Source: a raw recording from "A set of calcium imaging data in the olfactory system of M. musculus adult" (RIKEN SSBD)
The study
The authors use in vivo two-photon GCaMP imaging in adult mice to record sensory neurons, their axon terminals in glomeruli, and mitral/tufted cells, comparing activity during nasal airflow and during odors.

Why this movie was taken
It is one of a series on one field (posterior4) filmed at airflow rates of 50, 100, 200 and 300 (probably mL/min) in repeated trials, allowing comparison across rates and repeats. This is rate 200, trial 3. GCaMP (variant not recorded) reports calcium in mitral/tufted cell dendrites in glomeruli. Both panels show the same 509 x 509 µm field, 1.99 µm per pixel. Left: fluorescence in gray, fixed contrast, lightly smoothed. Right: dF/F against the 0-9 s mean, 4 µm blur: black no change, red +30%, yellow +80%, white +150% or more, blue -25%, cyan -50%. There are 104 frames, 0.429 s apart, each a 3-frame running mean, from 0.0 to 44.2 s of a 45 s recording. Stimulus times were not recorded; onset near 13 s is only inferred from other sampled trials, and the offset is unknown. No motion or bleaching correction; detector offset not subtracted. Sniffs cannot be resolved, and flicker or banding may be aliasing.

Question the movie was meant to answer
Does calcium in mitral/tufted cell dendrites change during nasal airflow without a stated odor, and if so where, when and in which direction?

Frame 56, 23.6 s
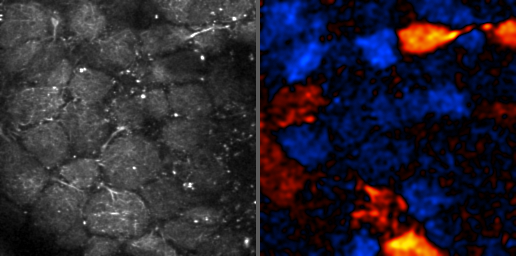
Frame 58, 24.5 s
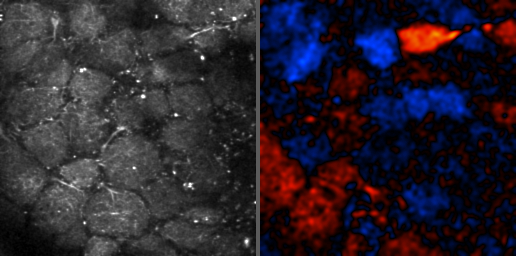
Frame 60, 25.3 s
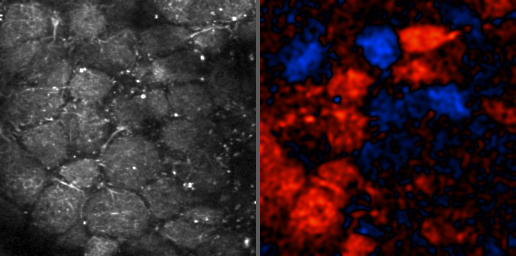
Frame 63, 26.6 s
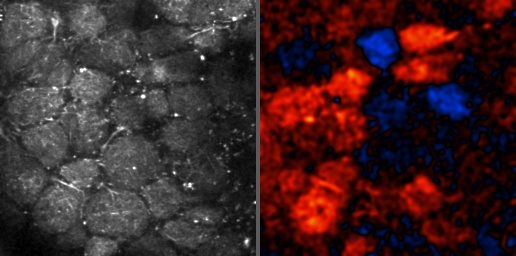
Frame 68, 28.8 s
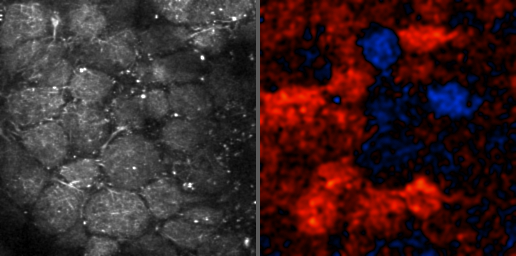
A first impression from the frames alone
The end of airflow appears to recruit a second glomerular map with staggered latencies. As bottom-edge and right-edge tufts collapse at 24.5 s, the lower-left tufts and those left of centre rise, then the tuft below the wedge by 24.9 s and the upper left-edge tuft by 26.2 s. Several were suppressed or barely driven during airflow. Earlier notes report recurrence in repeats. Passive recovery would stop at baseline, so overshoot points to rebound, disinhibition or separate off input. Stimulus offset is inferred, not recorded.

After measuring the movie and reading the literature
Some smell-centre units brighten as airflow apparently ends
In all six recordings of one patch of a mouse's smell centre, three units reliably brightened above resting level just as other, airflow-driven units faded, and several neighbours did so less reliably, but the stop time of the air was not recorded and the cause is untested.

The decisive tests, changing airflow duration, imaging sensory terminals, recording breathing and blocking GABA, cannot be done here, and no valve trace exists. What follows concerns one field in six movies.

Air through the nose brightens some tufts of mitral/tufted dendrites and dims others. Near 24 s, as a strongly driven bottom tuft collapses, others rise. In the main movie six tufts go from 5-29% below baseline to 20-45% above it. Drift is at most 0.3 px, and a 3-frame mean of passive recovery gives no overshoot.

Over six movies these tufts exceed their own pre-stimulus maximum in 31 of 36 cases, against 2 of 30 for comparison tufts. Surround subtraction cuts this to 23 of 36. The tufts below the wedge, at the bottom edge and upper left-of-centre hold up (17 of 18); the other three do not (6 of 18) and may share a wider rise or background. A sham event before the stimulus passes in 11 of 36 where the real one passes in 34, so repetition carries the evidence. The map of change correlates at 0.92-0.93 between the 200 trials; pre-stimulus maps do not repeat.

The stagger is half right. Fast tufts reach half-rise within 24.3-25.3 s at 200, too close to order. The upper left-edge tuft (26.2-26.6 s) and large lower tuft (29.0-31.2 s) are later in three of three trials, but both also fire at onset. Only the upper left-edge tuft clearly returns later at 300, in one trial; the large lower tuft is ambiguous. Block latencies also shift by about half a second with rate.

'Second map' goes too far: on and off areas overlap at chance. Simple rebound is incomplete. At 50, four of six fast tufts were not below baseline before the event, and suppressed areas overshot less often in five of six movies. Against that, one tuft overshot more when more suppressed, the tuft below the wedge had slipped 7-8 points from its immediate pre-stimulus level at 50 and 100, and silent tufts can hide inhibition. Disinhibition, off-type sensory input and altered breathing all remain. A fixed delay from onset is also possible with one apparent duration.

Off responses, rebound and concentration-dependent switching are known for odor in mouse juxtaglomerular cells, with off responses also in a few glomerular regions (PMC3578271). What remains as new is the airflow stimulus, the mitral/tufted tufts and the repeated field-wide pattern. The likely source was not readable and its Figure 1E may show it. I rate this a repeatable new case of a known kind, mechanism untested.

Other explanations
Movement, focus or display: about 2%. Drift 0.3 px or less; tufts move oppositely with tuft-shaped borders in 6/6 movies.

Averaging or baseline choice: a 3-frame mean of a passive return to baseline gives no overshoot, and 31/36 holds for three baselines. Averaging and row scanning can create apparent order within the fast group.

Shared background or out-of-focus light: not excluded for the lower-left, small lower-left and lower left-of-centre tufts (1, 3 and 2 of 6 after surround subtraction); unlikely for the other three (17/18).

Spontaneous activity: unlikely for the group (sham 11/36, real 34/36), open for the lower-left tuft (3/6). The tuft right of the large one passes in 0/6 at 24-29 s.

Passive recovery: excluded where overshoot is reliable; adequate for the right-hand and upper suppressed tufts, still below baseline at 26-28.5 s in most movies.

Fixed delay from airflow onset: about 15%; all six movies seem to share one duration.

Breathing change or residual odor in the air: open; no breathing trace or odor control was examined.

Separate second map: weak. On-off overlap equals chance (0.11-0.18 observed, 0.10-0.19 expected) and correlation is -0.18 to 0.00 in six movies. The off pattern differs from the on pattern but is not its complement. Residual on-activity is included in the off map and biases this.

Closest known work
Nearest opened: PMC3578271 (Homma et al. 2013). Mouse bulb, two-photon calcium, odor. Off responses whose latency followed stimulus duration; 2% of 91 responding glomerular regions and 3% of responding cells were off; 4 of 7 inhibited cells rebounded; 8 of 492 on cells became inhibited at higher concentration. Left as new: the stimulus (airflow with no stated odor), mitral/tufted dendritic tufts, and a repeatable pattern over one field with late tufts. They varied duration; this dataset does not.

PMC13116878 (passages): says earlier work found airflow responses in about 50% of glomeruli for sensory axons and 80% for mitral-cell dendrites. On responses; no off pattern in what I read.

PMC8127944 (passages): mouse mitral/tufted glomeruli in plumes; counts 1 s after the plume because inhibition can cause rebound in tufted cells.

PMC8059884 (passages): mitral/tufted suppression nearly always matched by reduced glutamate input; favours an input-level account. Odor.

PMC3027679 (passages): rat; deodorised airflow patterns mitral/tufted activity; no off response in those passages.

PMC8691435 (abstract in a check, passages): clean air drives honey bee glomeruli; off responses not established from what I read.

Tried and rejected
- Drift and registration: too small.
- Row-scan skew: corrected; order inside the fast group not resolved.
- Baseline choice: 31/36 with each of three.
- Surround subtraction: went against the full claim, 31/36 -> 23/36, so it was narrowed to three strong tufts.
- Sham event: 11/36 by the same 7 s rule.
- Onset at exactly the same time at all rates: withdrawn. Median block latency is 0.5-0.8 s later at 300 and 0.5-0.65 s earlier at 100 than at 200.
- Suppression depth predicting overshoot: wrong sign across blocks (rho 0.15 to 0.38), mixed within tufts over movies (-0.66 to 0.77).
- Spontaneous variability predicting off size: rho 0.30, p 0.22, only 19 regions, so not excluded.
- Flow-dependent delay in all late tufts: not supported.
- Ten literature searches found no airflow-off map in mouse mitral/tufted glomeruli.

